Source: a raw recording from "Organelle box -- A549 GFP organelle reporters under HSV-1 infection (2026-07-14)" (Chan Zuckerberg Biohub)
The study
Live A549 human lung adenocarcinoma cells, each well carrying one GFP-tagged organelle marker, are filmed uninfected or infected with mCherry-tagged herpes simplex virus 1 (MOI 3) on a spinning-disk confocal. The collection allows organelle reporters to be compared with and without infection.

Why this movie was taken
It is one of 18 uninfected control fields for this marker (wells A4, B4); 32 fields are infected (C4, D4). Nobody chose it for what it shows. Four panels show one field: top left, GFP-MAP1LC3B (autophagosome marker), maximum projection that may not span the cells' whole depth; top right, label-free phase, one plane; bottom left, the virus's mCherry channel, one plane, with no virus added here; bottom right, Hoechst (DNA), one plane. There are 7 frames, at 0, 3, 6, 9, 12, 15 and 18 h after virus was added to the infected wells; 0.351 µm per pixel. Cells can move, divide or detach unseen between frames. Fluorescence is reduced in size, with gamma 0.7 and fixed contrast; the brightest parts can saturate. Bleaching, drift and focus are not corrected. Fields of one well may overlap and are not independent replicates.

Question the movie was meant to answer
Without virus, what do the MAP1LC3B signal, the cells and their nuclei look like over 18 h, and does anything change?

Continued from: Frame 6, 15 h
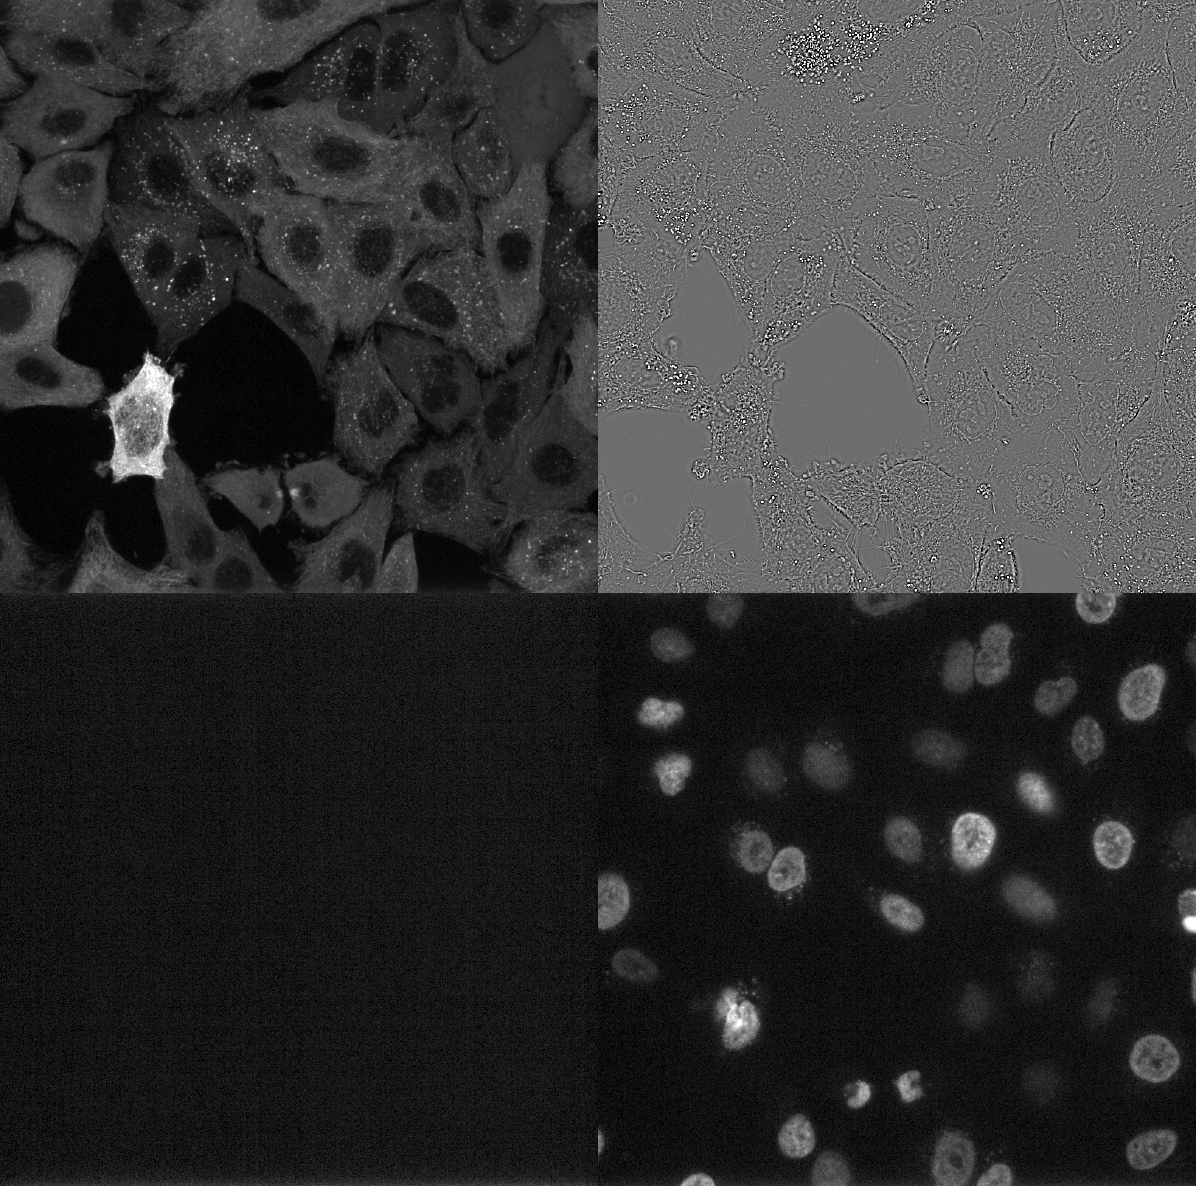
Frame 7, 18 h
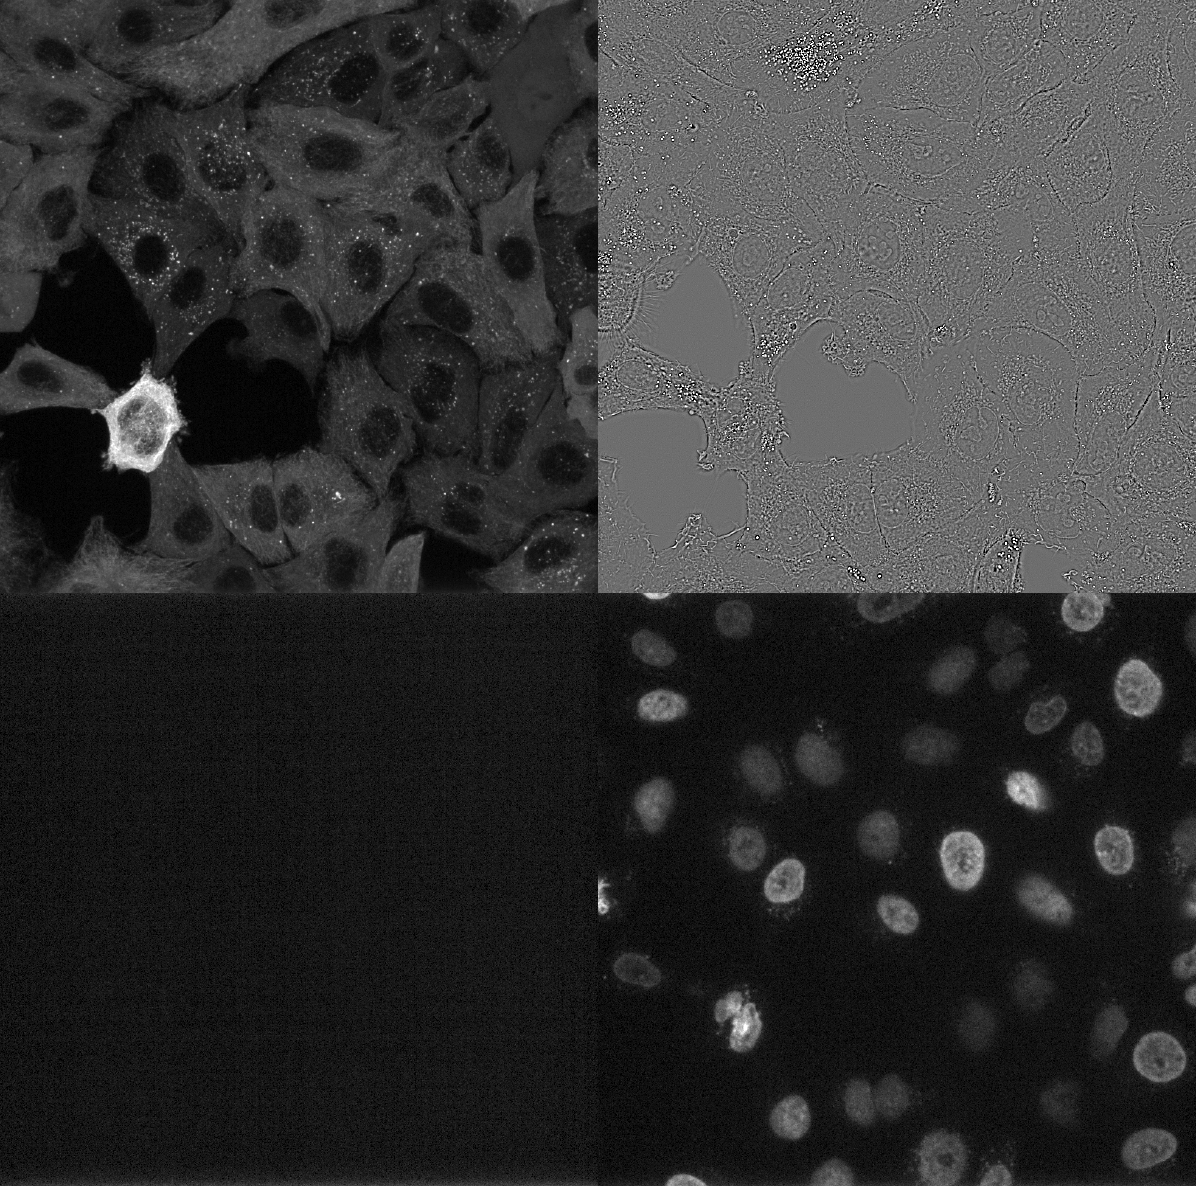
The newest daughters are completing mitotic exit. The two angular telophase cells below the open space have spread against each other, with oval, LC3-poor nuclei, and the facing bright spots are gone, fitting LC3 at a transient midbody. Both now carry puncta, with a bright clump in the right daughter, so LC3-positive structures reappeared within 3 h, made anew or inherited. The upper-left daughters' nuclei are smoother and evenly stained. At the right edge, the cell with large puncta and one large nucleus has probably divided unseen: two abutting cells with small nuclei now lie there. At the left edge, a cell has lost its dark nuclear area and shows bright, irregular DNA, possibly mitosis cut off by the field. In the right cell of the upper puncta-rich pair, a long-standing bilobed nucleus has parted into two, with no condensed stage caught, so this need not be a division.

Right of centre the gain in puncta since 12 h persists, clearest around nuclei in the lower cells, perhaps through crowding or nutrient depletion raising formation or slower clearance; flattening remains possible. It is local and modest: bright puncta per cell area are not up across the field, and this region still has fewer bright ones than at 0 h. The cluster's lowest member again has puncta mainly around one nucleus, so one binucleate cell or two overlapping cells remain possible.

The slender cell pushes a curled, ruffled lobe into open space. The bright cell is still attached after 18 h, its DNA multilobed: abnormal and apparently stressed, but not rapidly apoptotic.

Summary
GFP-MAP1LC3B reports a cytosolic pool plus puncta, where LC3 has probably been lipidated onto autophagosomes. Their number balances formation against clearance. At 0 h the A549 cells were mostly spread, with LC3-poor nuclei and puncta varying from cell to cell. By 6 h bright puncta per cell area had fallen to about half while a cluster of neighbours kept theirs. Proliferation then dominated. One cell was in prometaphase at 6 h, and its site held two interphase cells by 9 h. Another pair was in telophase at 9 h and interphase by 12 h. A further cell was in prometaphase at 12 h, and another pair in telophase at 15 h had spread by 18 h; several more divisions probably fell between frames. In prometaphase LC3 filled the former nuclear area, then was excluded again once nuclei re-formed. Nuclei in the field rose from roughly 31 to 45, though migration and focus affect this count. Open space shrank from about 45% to 17% of the field. Small puncta increased modestly right of centre at 15–18 h. One abnormal, very bright cell persisted throughout.

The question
Partly answered. Without virus the cells stay attached, move and divide. Their nuclei are mostly smooth and oval, with some lobed, and no field-wide death or nuclear damage appears (0–18 h); one compact, very bright Hoechst body sits beside a nucleus at the right edge (3–15 h). LC3 is diffuse, finely fibrous in many spread cells, with strongly unequal puncta; the cluster stays puncta-rich in every frame. What changes is an early fall in bright puncta (0–6 h), division and crowding, and a local late gain of puncta (15, 18 h) that does not raise the field's density. Two other uninfected fields also fall over 0–6 h, so a decline alone should not be credited to virus. Diffuse GFP dims by about a fifth over those hours, so bleaching, spreading or focus may explain part of it; relative to diffuse GFP the fall is nearer a quarter. The mCherry channel stays blank. The movie cannot show autophagic flux, and 3 h gaps hide events. Virus effects need comparison across wells.

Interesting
1. Bright LC3 spots mark young daughter pairs: two face each other across a cleft at upper left at 12 h and below the open space at 15 h, and single spots sit near the border in two other pairs. The 15 h spots are gone at 18 h. LC3 may bind midbody microtubules, or vesicles may gather there. The recurrence is clear; the identity is a guess. Test with tubulin co-imaging every few minutes and a lipidation-deficient LC3 (G120A).

2. Small Hoechst specks surround several nuclei, already by 3 h and including those of the puncta-rich cluster at 15–18 h; other uninfected fields in both wells show them too. They could be dye in lysosomes, mitochondrial DNA, cytoplasmic DNA fragments or mycoplasma; DNA staining alone often gives equivocal mycoplasma results (PMC12270630). Test with mycoplasma PCR, LAMP1 and mitochondrial markers.

3. The GFP-bright cell with bright, multilobed DNA stays attached for 18 h, losing most of its blebs and spreading from about 400 to 570 µm² or more. Heavy reporter expression may stress it, or a failed mitosis may have left it multinucleate. Its survival is clear; the cause is unknown. Test with caspase-3/7 and lamin reporters. Such cells could be miscounted as virus-killed.

4. One large interphase cell at upper right (9–18 h) has even LC3 with no nuclear exclusion and almost no puncta. Cleaved, free GFP is one guess; blotting sorted cells for free GFP would test it.

